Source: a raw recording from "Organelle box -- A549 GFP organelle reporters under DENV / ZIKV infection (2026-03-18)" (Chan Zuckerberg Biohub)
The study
Live A549 human lung adenocarcinoma cells, each well carrying one GFP-tagged organelle marker, are imaged in 3D every 6 h on a spinning-disk confocal, uninfected or after dengue or Zika virus is added.

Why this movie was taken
It is one of 8 fields from dengue well C3 with the VPS35 marker, in a collection made to follow organelles over time under each condition; Zika (D3) and uninfected (B3) fields share the layout and fixed contrast. It was not chosen for what it shows. Left: GFP-tagged VPS35, marking retromer/endosomes, as a maximum projection that may not span the full cell depth; reduced in size, gamma 0.7, brightest parts may saturate. Right: label-free phase of the same field, one plane, reconstructed from brightfield. Scale 0.353 µm per pixel. Four frames, at 0, 6, 12 and 18 h after the first; filming began a few hours after virus was added, dose not given. No channel reports which cells are infected. Cells can move, divide or detach unseen between frames. Bleaching, drift and focus are not corrected. Fields of one well may overlap and are not independent replicates.

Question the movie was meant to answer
Do the VPS35-GFP signal and the cells' appearance in phase change over 18 h in a dengue-virus well, and if so how?

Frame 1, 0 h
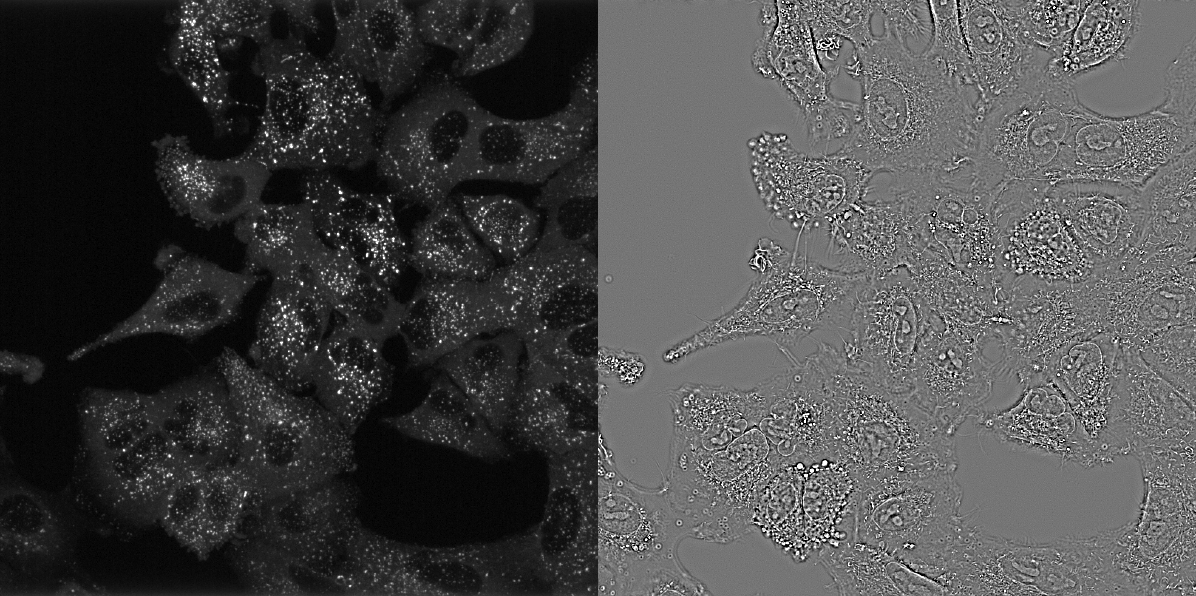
These A549 lung epithelial cells sort endosomal cargo with retromer, whose core subunit VPS35 carries the GFP. VPS35 cycles between the cytosol and endosome membranes, where, in other work, RAB7 and SNX3 help recruit it and it sends receptors back to the Golgi or the plasma membrane instead of to lysosomes. The cells show both pools: puncta mark retromer-bearing endosomes and a dim haze marks the cytosolic fraction, while nuclei are largely excluded. In several cells the puncta gather beside the nucleus, as expected for endosomes carried inward along microtubules; in others they are scattered.

Dengue virus enters by endocytosis, fuses from acidified endosomes and replicates on remodelled ER, so infection could disturb endosome number, position or retromer recruitment. The first frame comes hours after virus addition and is not a pre-infection baseline.

The cells already differ: some hold large, bright puncta, neighbours only fine, faint ones, which may reflect expression level or endosomal state. Most are spread in a patchy monolayer with clear nuclei and nucleoli, but a few are packed with refractile granules or vesicles, and one at a free edge has a knobbly margin. These may be stressed, but nothing here identifies them as infected.

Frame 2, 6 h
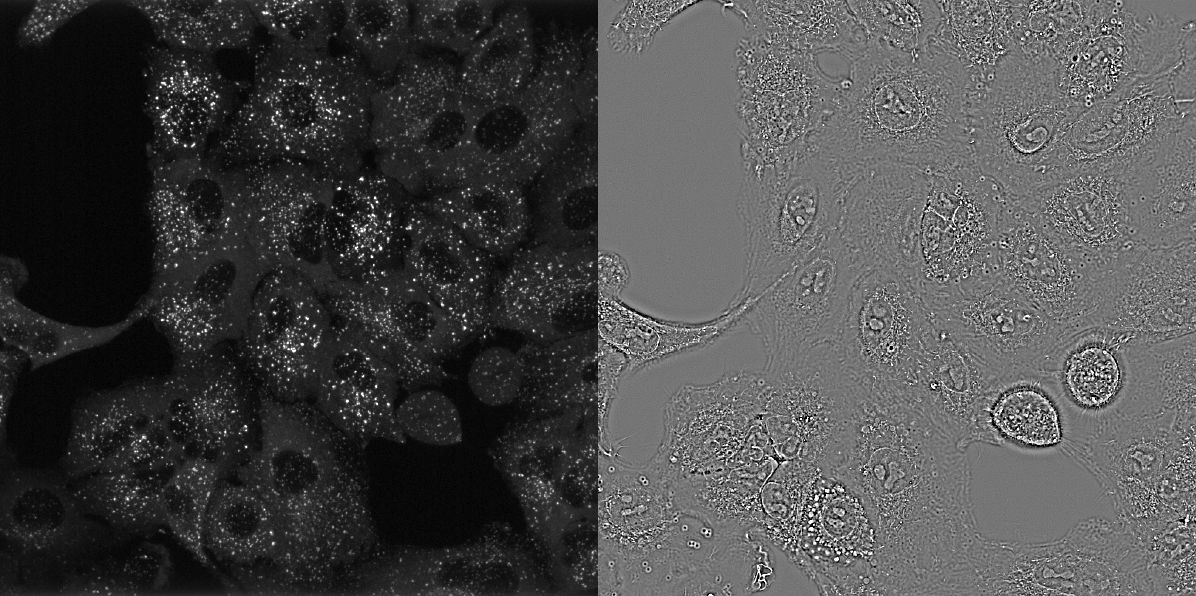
Over these six hours the A549 cells behave mainly like a living, motile epithelium: they spread and close several gaps, so cells now cover about 82% of the field against 72% before, and flattened cells with clear nuclei line the free edge where the knobbly cell sat. That cell may have respread or been replaced; six-hour spacing cannot tell, but its earlier look need not have meant lasting damage.

Retromer stays on endosomes. VPS35 puncta keep the same density per cell area, many still beside nuclei, and cells with coarse, bright puncta persist among finely speckled neighbours.

The clearest new event is two cells rounded up beside the gap, where two spread cells lay at 0 h, the lower with a lobed or multiple nucleus. Fine retraction fibres radiate from both and nuclear exclusion is lost. Their VPS35 puncta remain, about as dense as in the sheet but fainter. Mitotic rounding after nuclear envelope breakdown fits best, and a granular band across one could be a metaphase plate, but cells rounding as they lose adhesion also leave retraction fibres [PMC10165398]. A granule-packed cell near the centre is no longer seen, while one in the lower group stays packed. Nothing here ties these changes to dengue.

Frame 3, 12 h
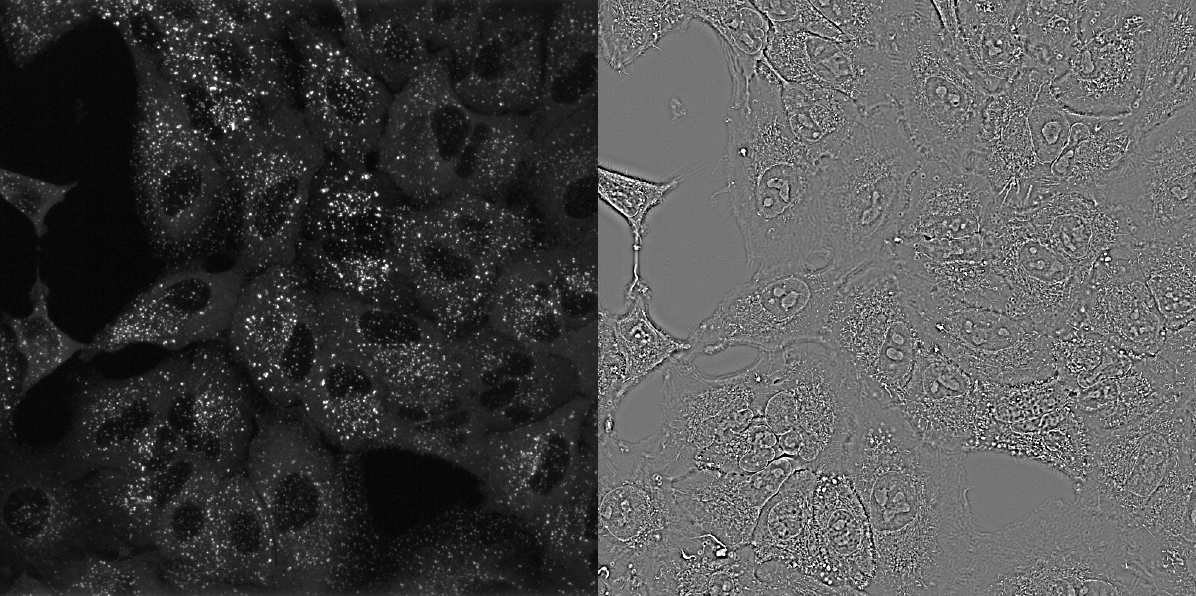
Mitosis seems to have ended abnormally in this interval, while retromer stays on its endosomes. The two rounded cells are gone, and where they stood lie spread cells with several nuclei each: one has at least four unequal nuclear compartments, the smallest several micrometres across, and the granular cell bordering the gap has several small, irregular ones. VPS35 puncta are back around them. Respreading after mitosis without clean nuclear separation would explain this; in other work cells that slip out of mitosis get deformed nuclei [PMC13672370]. At least one likely precursor already had a lobed or multiple nucleus, and daughters pressed together or replacement by neighbours are not excluded.

The central cell with coarse VPS35 puncta and weak cytosolic haze has reorganised. Its one large cluster of puncta is now two, on opposite sides of a close pair of lobed nuclei. Since it already held more than one nuclear compartment at 0 and 6 h, and no boundary separates the nuclei now, a recent division need not be invoked: endosomes may have regrouped around two microtubule-organising centres.

At the opposite free edge, two contracted cells are joined by a thin, beaded tether, either a late division bridge or a stretched contact. Refractile granules are less striking in the lower cell group. No field-wide retromer loss or dengue-specific damage is evident.

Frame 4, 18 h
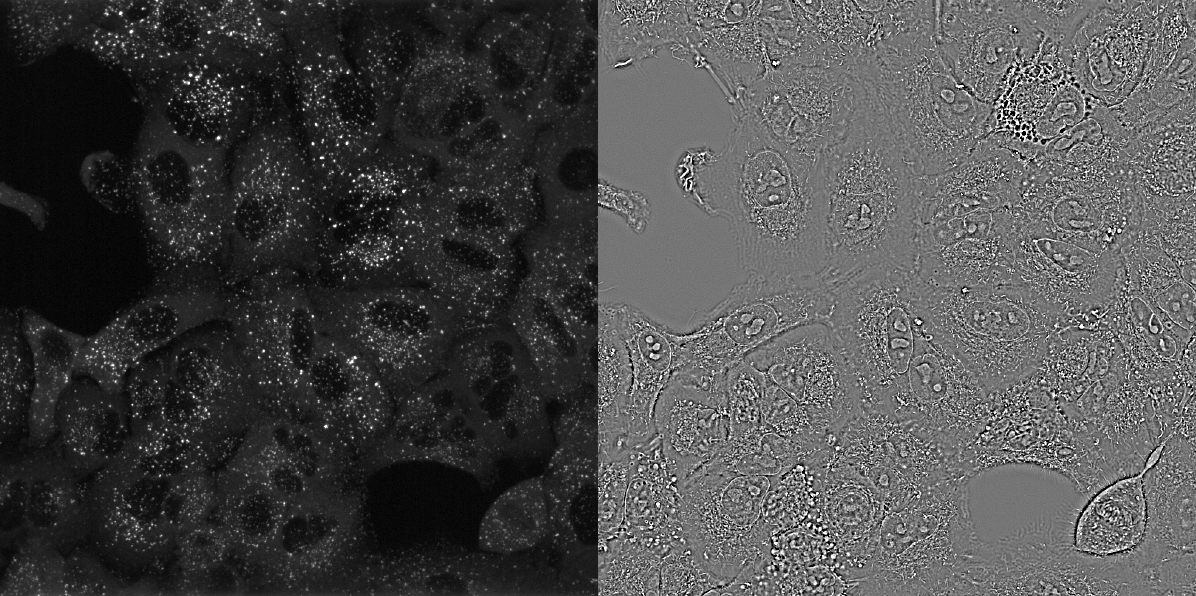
The A549 sheet keeps rearranging, and retromer stays on endosomes to the end. The tether between the two edge cells is gone: the lower cell has apparently spread against its neighbour, while only an elongated piece of cell remains near the upper one's position. In the cell lining the free edge, VPS35 puncta have shifted from one side of the nucleus to the other, probably following the microtubule-organising centre as it repolarised. The central coarse-punctate cell keeps its lobed nuclei between two clusters of puncta, and the multinucleate cells beside the lower gap are still spread and multinucleate, so that state outlasts one interval.

The clearest new stress-like form is an upper cell, smooth at 12 h, now packed with vacuole-like bodies that look dark in phase, around an intact nucleus. Bright granules are prominent again in the lower group. Neither kind has matching bright VPS35, so they are probably not retromer-rich endosomes; their opposite contrast suggests different contents, or only different focus. A folded, refractile crescent at the free edge has no nucleus and adjoins a thin sheet with puncta, so it is probably a ruffled or retracting lamella. Beside the lower gap a contracted, tailed cell with retraction fibres has a brighter VPS35 haze, with puncta still present. Puncta across the field are about a tenth dimmer but equally dense. Without an infection marker, dengue's role stays unresolved.

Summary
Retromer cycles between cytosol and endosome membranes, where it rescues cargo from lysosomal degradation. In these A549 cells both VPS35 pools persist from 0 to 18 h: puncta on endosomes, often gathered beside the nucleus, over a dim cytosolic haze largely excluded from nuclei. Cells with coarse, bright puncta and finely speckled neighbours coexist throughout.

The larger changes are in the cells themselves. Cells spread and close gaps, covering about 72% of the field at 0 h, 82% at 6 h and 90% at 18 h. At 6 h two cells beside the lower gap are rounded, with retraction fibres and fainter VPS35 puncta. By 12 h spread cells with several unequal nuclei lie there, and they are still multinucleate at 18 h, which suggests mitosis that ended without clean nuclear separation. The central coarse-punctate cell, already with more than one nuclear compartment at 0 and 6 h, changes from one cluster of puncta to two between 6 and 12 h. Edge cells joined by a tether at 12 h have lost it by 18 h. Granule-packed cells are present from 0 h; one near the centre is no longer seen at 6 h, and an upper cell fills with dark vacuole-like bodies between 12 and 18 h.

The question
The movie answers this partly. VPS35 stays punctate in all four frames, at a steady 6.2 to 6.4 puncta per 100 µm² of cell area, with no field-wide dispersal, aggregation or relocation. Two uninfected fields give 6.0 to 7.1. Puncta are about a tenth dimmer at 18 h than at 12 h. Their width is unchanged, so defocus is unlikely; bleaching or cell shape could contribute. Smaller drops occur in the uninfected fields, and two other dengue fields show almost none, so it is not a consistent dengue effect. In phase, the sheet becomes more continuous, cells round up and become multinucleate, and one cell becomes vacuolated. Rounded, binucleate and granular cells also occur in the uninfected well, so none of these is specific to dengue. Whether dengue caused any of it is not answered: there is no infection marker or pre-infection frame, and the uninfected fields start sparser and lack 6 h. Normal looks do not rule out infection, since fully infected A549 cells showed no obvious morphological change at 28 h in other work [PMC3966871]. A response confined to a few cells could be missed.

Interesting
1. Two rounded cells at 6 h are followed by multinucleate cells in the same place at 12 and 18 h. Mitotic slippage or failed cytokinesis could do this, or daughters pressed together could mimic it; at least one likely precursor already had a lobed or multiple nucleus. Confidence is moderate for multinucleation, low for the route. Imaging every few minutes with DNA and membrane dyes, in infected and uninfected wells, would decide.

2. Coarse puncta persist in the central cell from 0 to 18 h and split into two clusters by 12 h. Endosomes may have regrouped around two microtubule-organising centres in a multinucleate cell, or the cell may have divided unseen. Confidence is moderate for persistence, low for cause. A centrosome marker with a membrane dye would test this.

3. Bright granules fill some cells, and dark vacuole-like bodies fill an upper cell at 18 h, without matching bright VPS35. They could be lipid droplets, swollen lysosomes or vacuoles, and the two kinds may differ. Confidence is moderate that they are not retromer-rich, low on identity. Lipid and lysosome dyes, with dengue NS3 or double-stranded RNA staining in infected and uninfected wells, would show what they are and whether they track infection.

